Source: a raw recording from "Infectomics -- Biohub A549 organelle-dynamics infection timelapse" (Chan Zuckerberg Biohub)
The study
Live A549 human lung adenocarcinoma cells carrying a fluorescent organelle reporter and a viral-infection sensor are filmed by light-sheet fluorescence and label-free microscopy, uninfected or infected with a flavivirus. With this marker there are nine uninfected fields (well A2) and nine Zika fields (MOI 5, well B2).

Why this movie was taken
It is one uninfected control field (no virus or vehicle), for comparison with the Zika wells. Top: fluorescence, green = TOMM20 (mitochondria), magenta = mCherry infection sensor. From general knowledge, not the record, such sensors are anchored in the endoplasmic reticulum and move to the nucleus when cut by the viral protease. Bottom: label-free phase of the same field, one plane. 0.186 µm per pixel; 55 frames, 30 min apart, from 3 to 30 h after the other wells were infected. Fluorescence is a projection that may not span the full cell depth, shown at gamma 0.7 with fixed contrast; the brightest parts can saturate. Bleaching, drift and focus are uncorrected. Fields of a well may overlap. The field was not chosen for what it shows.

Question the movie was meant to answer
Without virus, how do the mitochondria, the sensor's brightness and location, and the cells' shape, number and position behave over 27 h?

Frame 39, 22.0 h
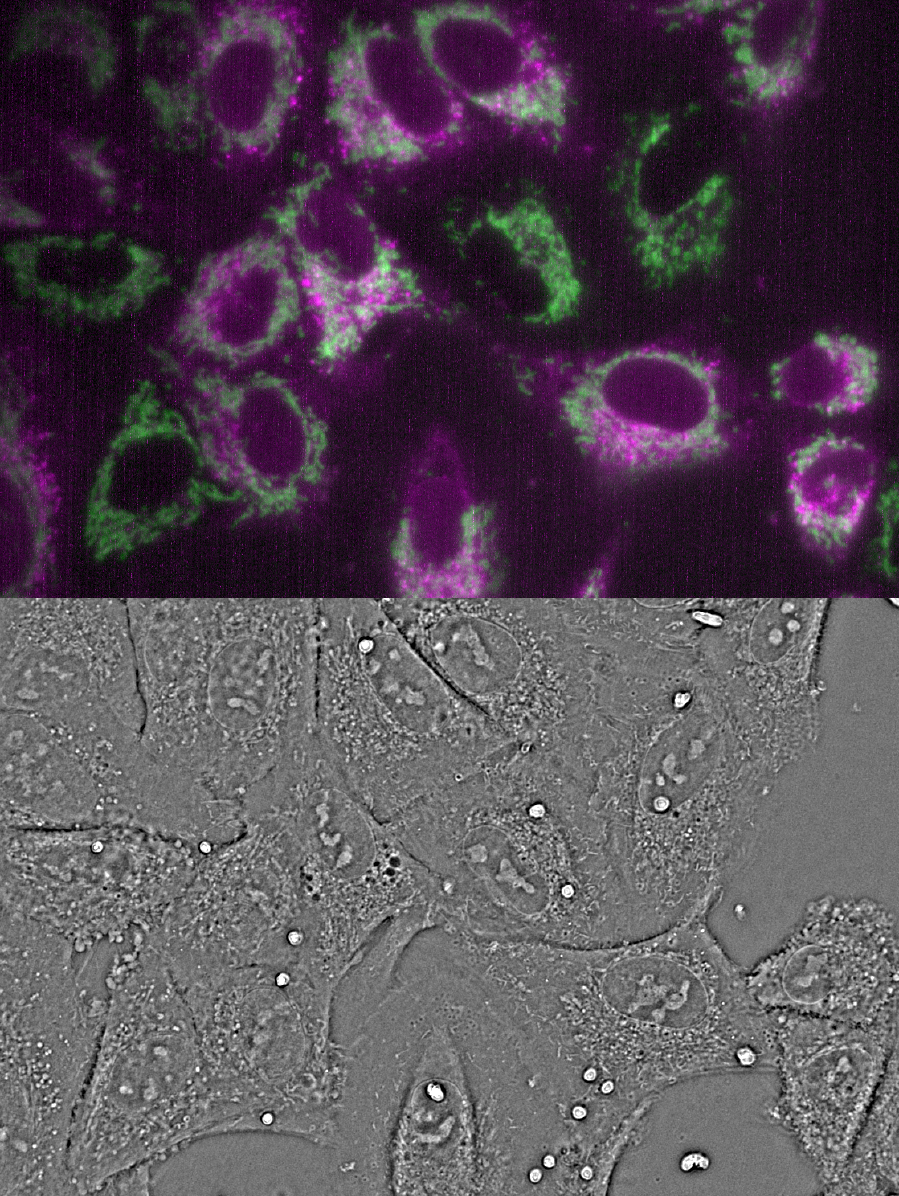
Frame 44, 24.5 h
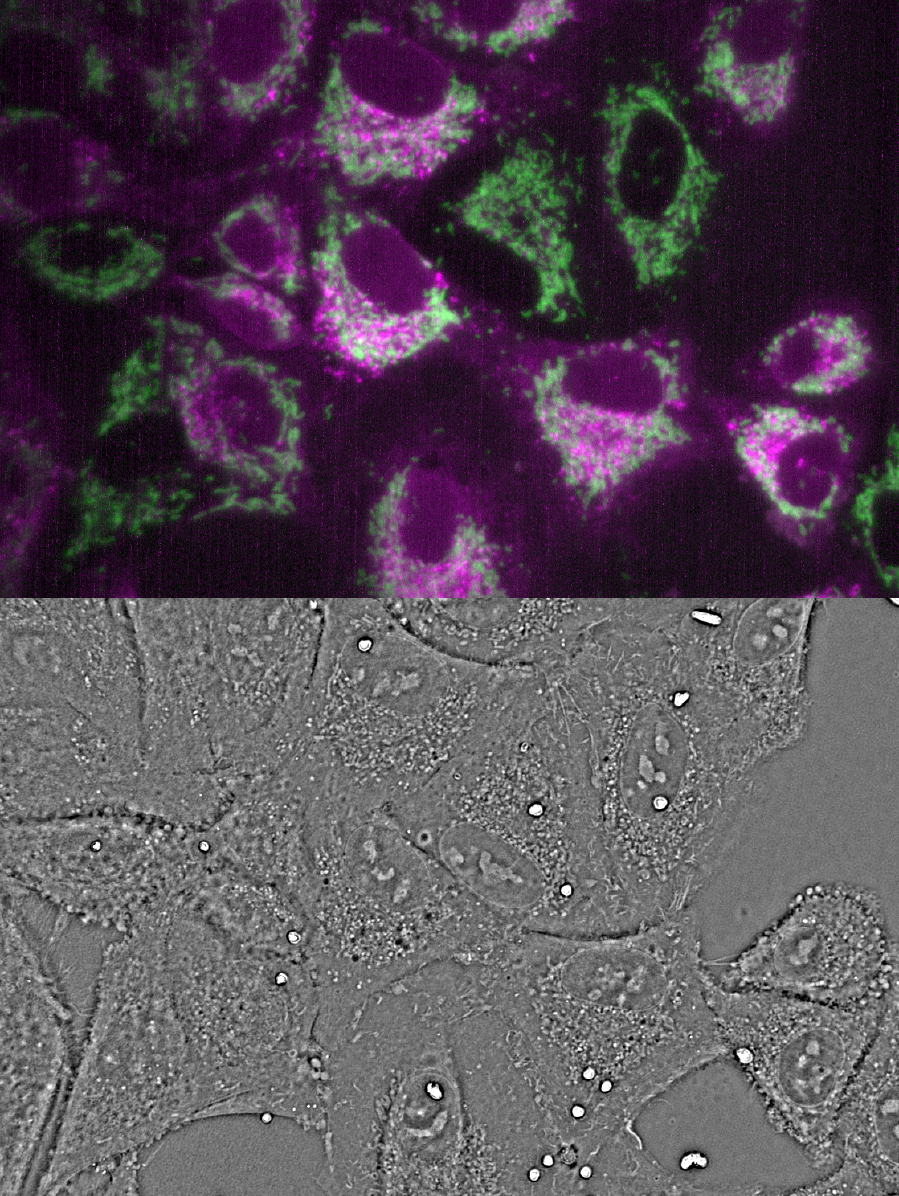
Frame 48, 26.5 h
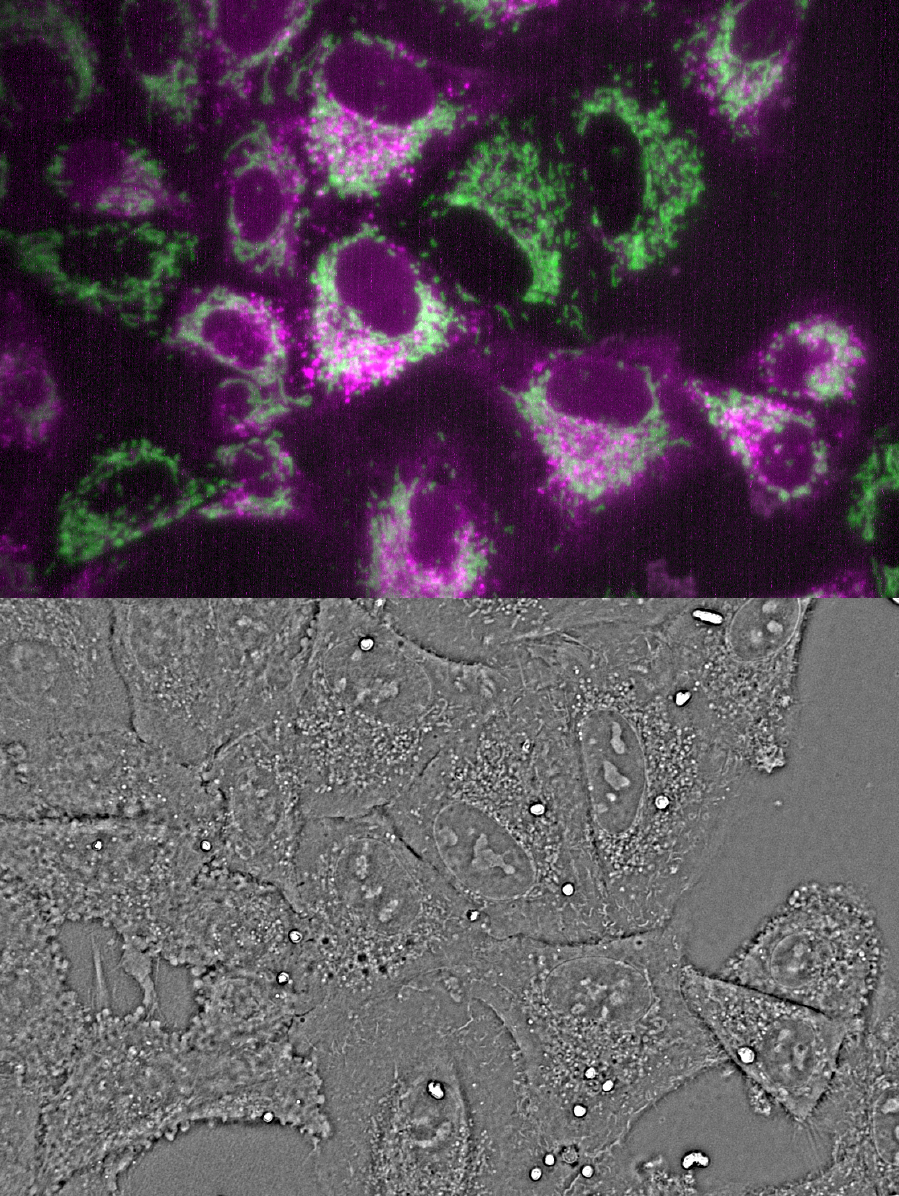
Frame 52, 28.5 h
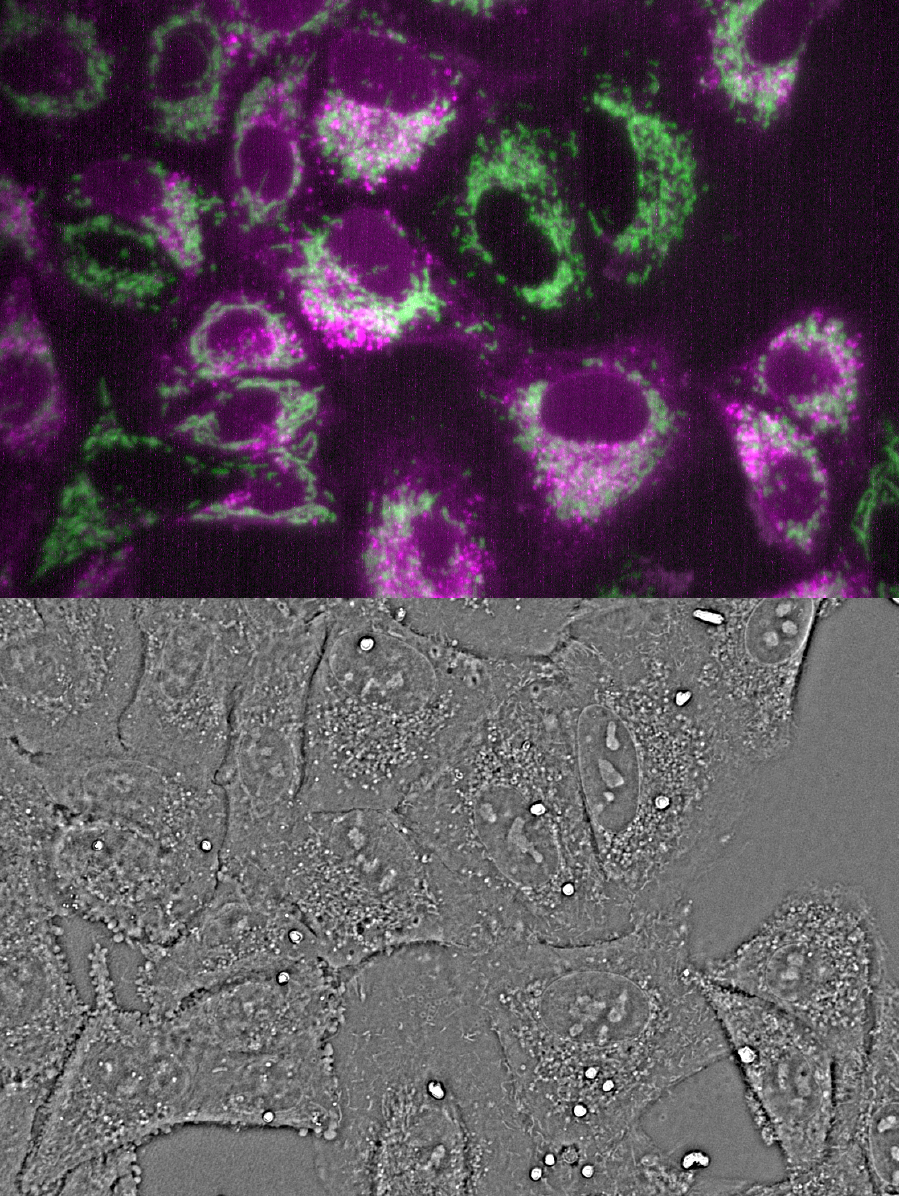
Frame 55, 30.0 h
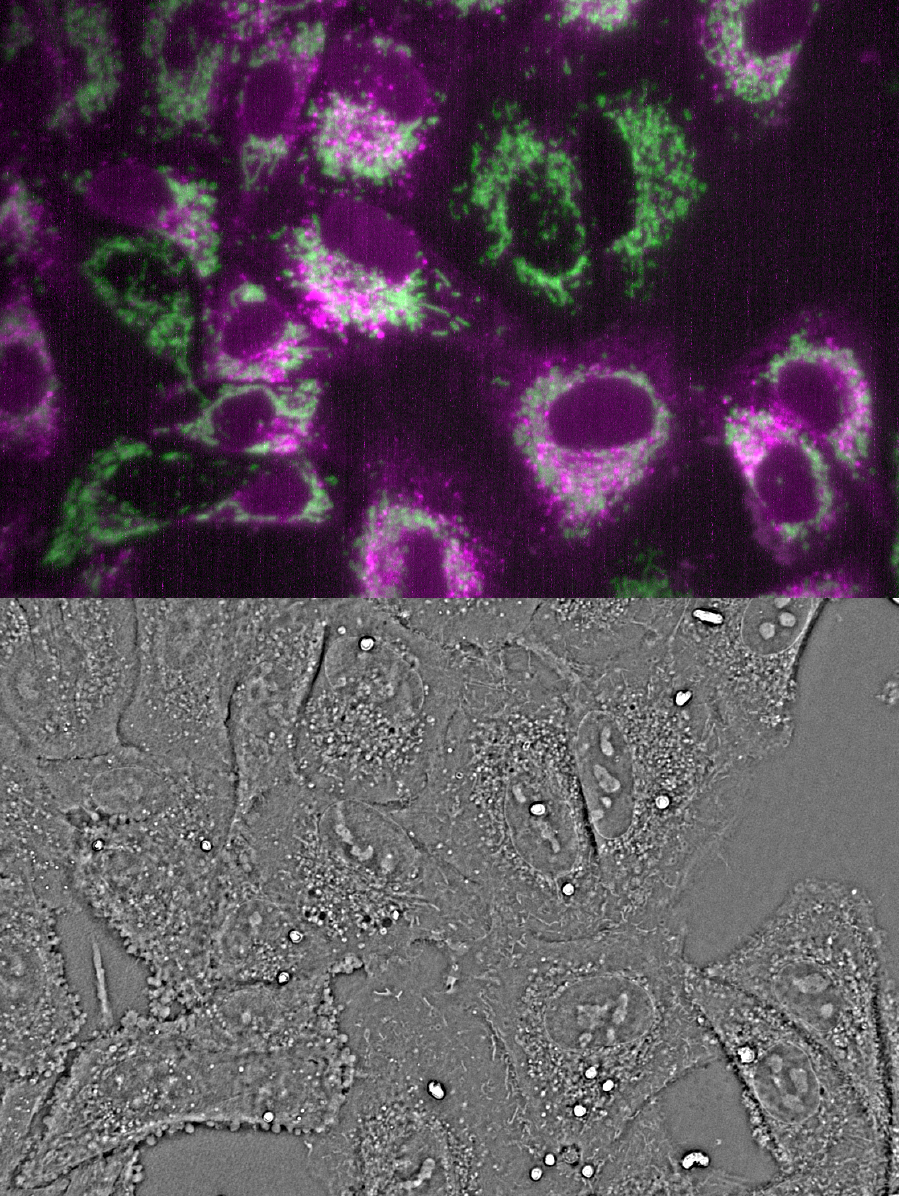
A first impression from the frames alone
Sensor rises late in one uninfected cell, in nucleus and perinuclear puncta together, about when its neighbour contracts and divides. The frames show this cell's puncta becoming larger, brighter and more numerous along its leading side from about 22-23.5 h. The summary records an almost twofold rise in its nuclear haze. The nuclear and perinuclear pools rise together, which argues against protease-like transfer from one to the other. The rise overlaps the neighbour's contraction and the widening of the squeezing cell's nucleus. Cell-cycle growth, lysosomal build-up of acid-resistant mCherry, renewed transgene expression and height or focus changes are all possible causes. A threshold on nuclear brightness alone could score this cell as infected, whereas a nuclear-to-perinuclear ratio might not.

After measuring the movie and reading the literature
Late sensor rise mostly reflects an imaging change
One uninfected cell seems to brighten just as its neighbour divides, but all eight sensor-bearing cells measured, in three movies and two wells, brighten over the same hours and a piece of debris sharpens too, so most of the change probably comes from the imaging rather than from that cell.

The decisive test, depth-integrated sensor in raw volumes, cannot be run here. The movies are gamma-adjusted 8-bit projections that may not span the cells' depth, so projection and focus could themselves have produced the change.

The first reader singled out one uninfected cell whose sensor brightened in nucleus and perinuclear puncta while its neighbour contracted and divided. The brightening is in the pixels: comparing frames 38-41 with 46-48, the nucleus rises 1.5-fold and the perinuclear pool 1.65-fold, with their ratio nearly unchanged at 0.32 and 0.30. The reader was right that this is not transfer from ER to nucleus. In the Zika field, where nuclei do fill, they outshine the cytoplasm.

The cell is not alone. All eight sensor-bearing cells measured in three movies, including one in the Zika well, rise in nucleus, perinuclear region, puncta and mitochondrial label. All five movies have their largest rise in green contrast and in puncta number at frame 44. Sensor-free cells' mitochondria brighten 1.58-fold. Green contrast moves together frame by frame across fields, and no time-shifted comparison does as well. A fluorescent debris lump rises 1.5-fold at its peak while narrowing, with its total up only 6% by frame 46 and 21% by 48. That pattern is sharpening more than gain.

The best explanation is a shared change in fluorescence focus, alignment or projected depth. The shared timing is seen; the optical cause is inferred. 

Several measurements go against a complete account. In the Zika field red contrast and puncta do not follow the main movie frame by frame (r=0.09 and 0.18), and mean green rises only 4%. The debris total rises less than the nuclear haze. Label-free sharpness does not jump. This cell has the second-largest nuclear rise of eight, and the largest perinuclear and mitochondrial rises; relative to two neighbours its nucleus goes from 1.10 to 1.34 and back to 1.18. A small real or height-related excess in this cell, or a modest real rise across the plate, is therefore not excluded.

The neighbour contracts at frame 41 and has two daughters by 43. The cell's nuclear area shows no lasting widening. One coincidence with a plate-wide step gives no evidence for a neighbour effect. 

Late puncta counts in the control fields exceed early ones, so slow lysosomal build-up of mCherry, a known property (PMC3931630), is possible but unproven. 

The lesson is ordinary: absolute nuclear brightness here needs a same-frame reference. The nearest published reporter already uses a nuclear ratio (PMC9640912). Nothing biological is left as new.

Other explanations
1. Response to the neighbour's contraction/division: about 3%. For: frames 41-43 overlap. Against: 7 of 7 other cells rise too, 4 of them in other fields. Not tested by aligning to other divisions.
2. Real plate-wide culture change (for instance in expression or cell thickness, both wells): about 12%. For: nuclear haze rises more than the debris total. Against: debris sharpens and TOMM20 contrast rises too.
3. Lysosomal build-up of acid-resistant mCherry: about 15% as a minor contributor, under 5% as the cause of the step. For: late puncta counts exceed frames 1-8 in main (612 vs 368), other2 and other3 without a matching excess of green contrast (other5 also higher). Against: abrupt and shared with TOMM20; no lysosome marker.
4. Cell-specific height, focus or growth in S: about 25% as a contributor to the excess over T and M. For: its TOMM20 rises most of the eight (x1.70).
5. Protease-like release in S: under 1%. Nuclear/perinuclear ratio flat (0.32 to 0.30). The same Zika movie shows nuclei that fill.

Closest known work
Nearest opened: PMC9640912 (passages), FlavER, an ER-anchored protease-cleaved nuclear reporter in U2OS cells with DENV. Same: reporter type, scored as nuclear reporter/ER ratio, with no translocation in mock cells. Different: cells, virus, construct; no shared imaging step in the passages read.
PMC3931630 (passages opened): mCherry fluorescence persists in lysosomes and the tag can be released there. Same: possible source of puncta. Different: lysosomal fusion proteins.
PMC5472168 (BaSiC; not opened, search abstract only): corrects shading and temporal background drift in time-lapse data.
Left as new: nothing biological; only the timing of an imaging change in this dataset.

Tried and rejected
Automatic nuclear segmentation merged nuclei with cytoplasm; hand keyframes with local refinement were used instead. Background lift: the red 25th percentile steps up at frame 36 but is nearly flat at 41-48 in main, and cell values were background-subtracted. Saturation: red saturated pixels rise from 0.01% to about 0.3%, which understates late values. Pure gain: disfavoured because the debris narrows as its peak rises. My earlier description of the debris as stationary was wrong. A search for more fixed fluorescent objects returned bright spots that were not verified as inert, so they were not used. Region-grown nuclear areas are too noisy for the widening claim. Alignment to all divisions in all nine control fields was not done.

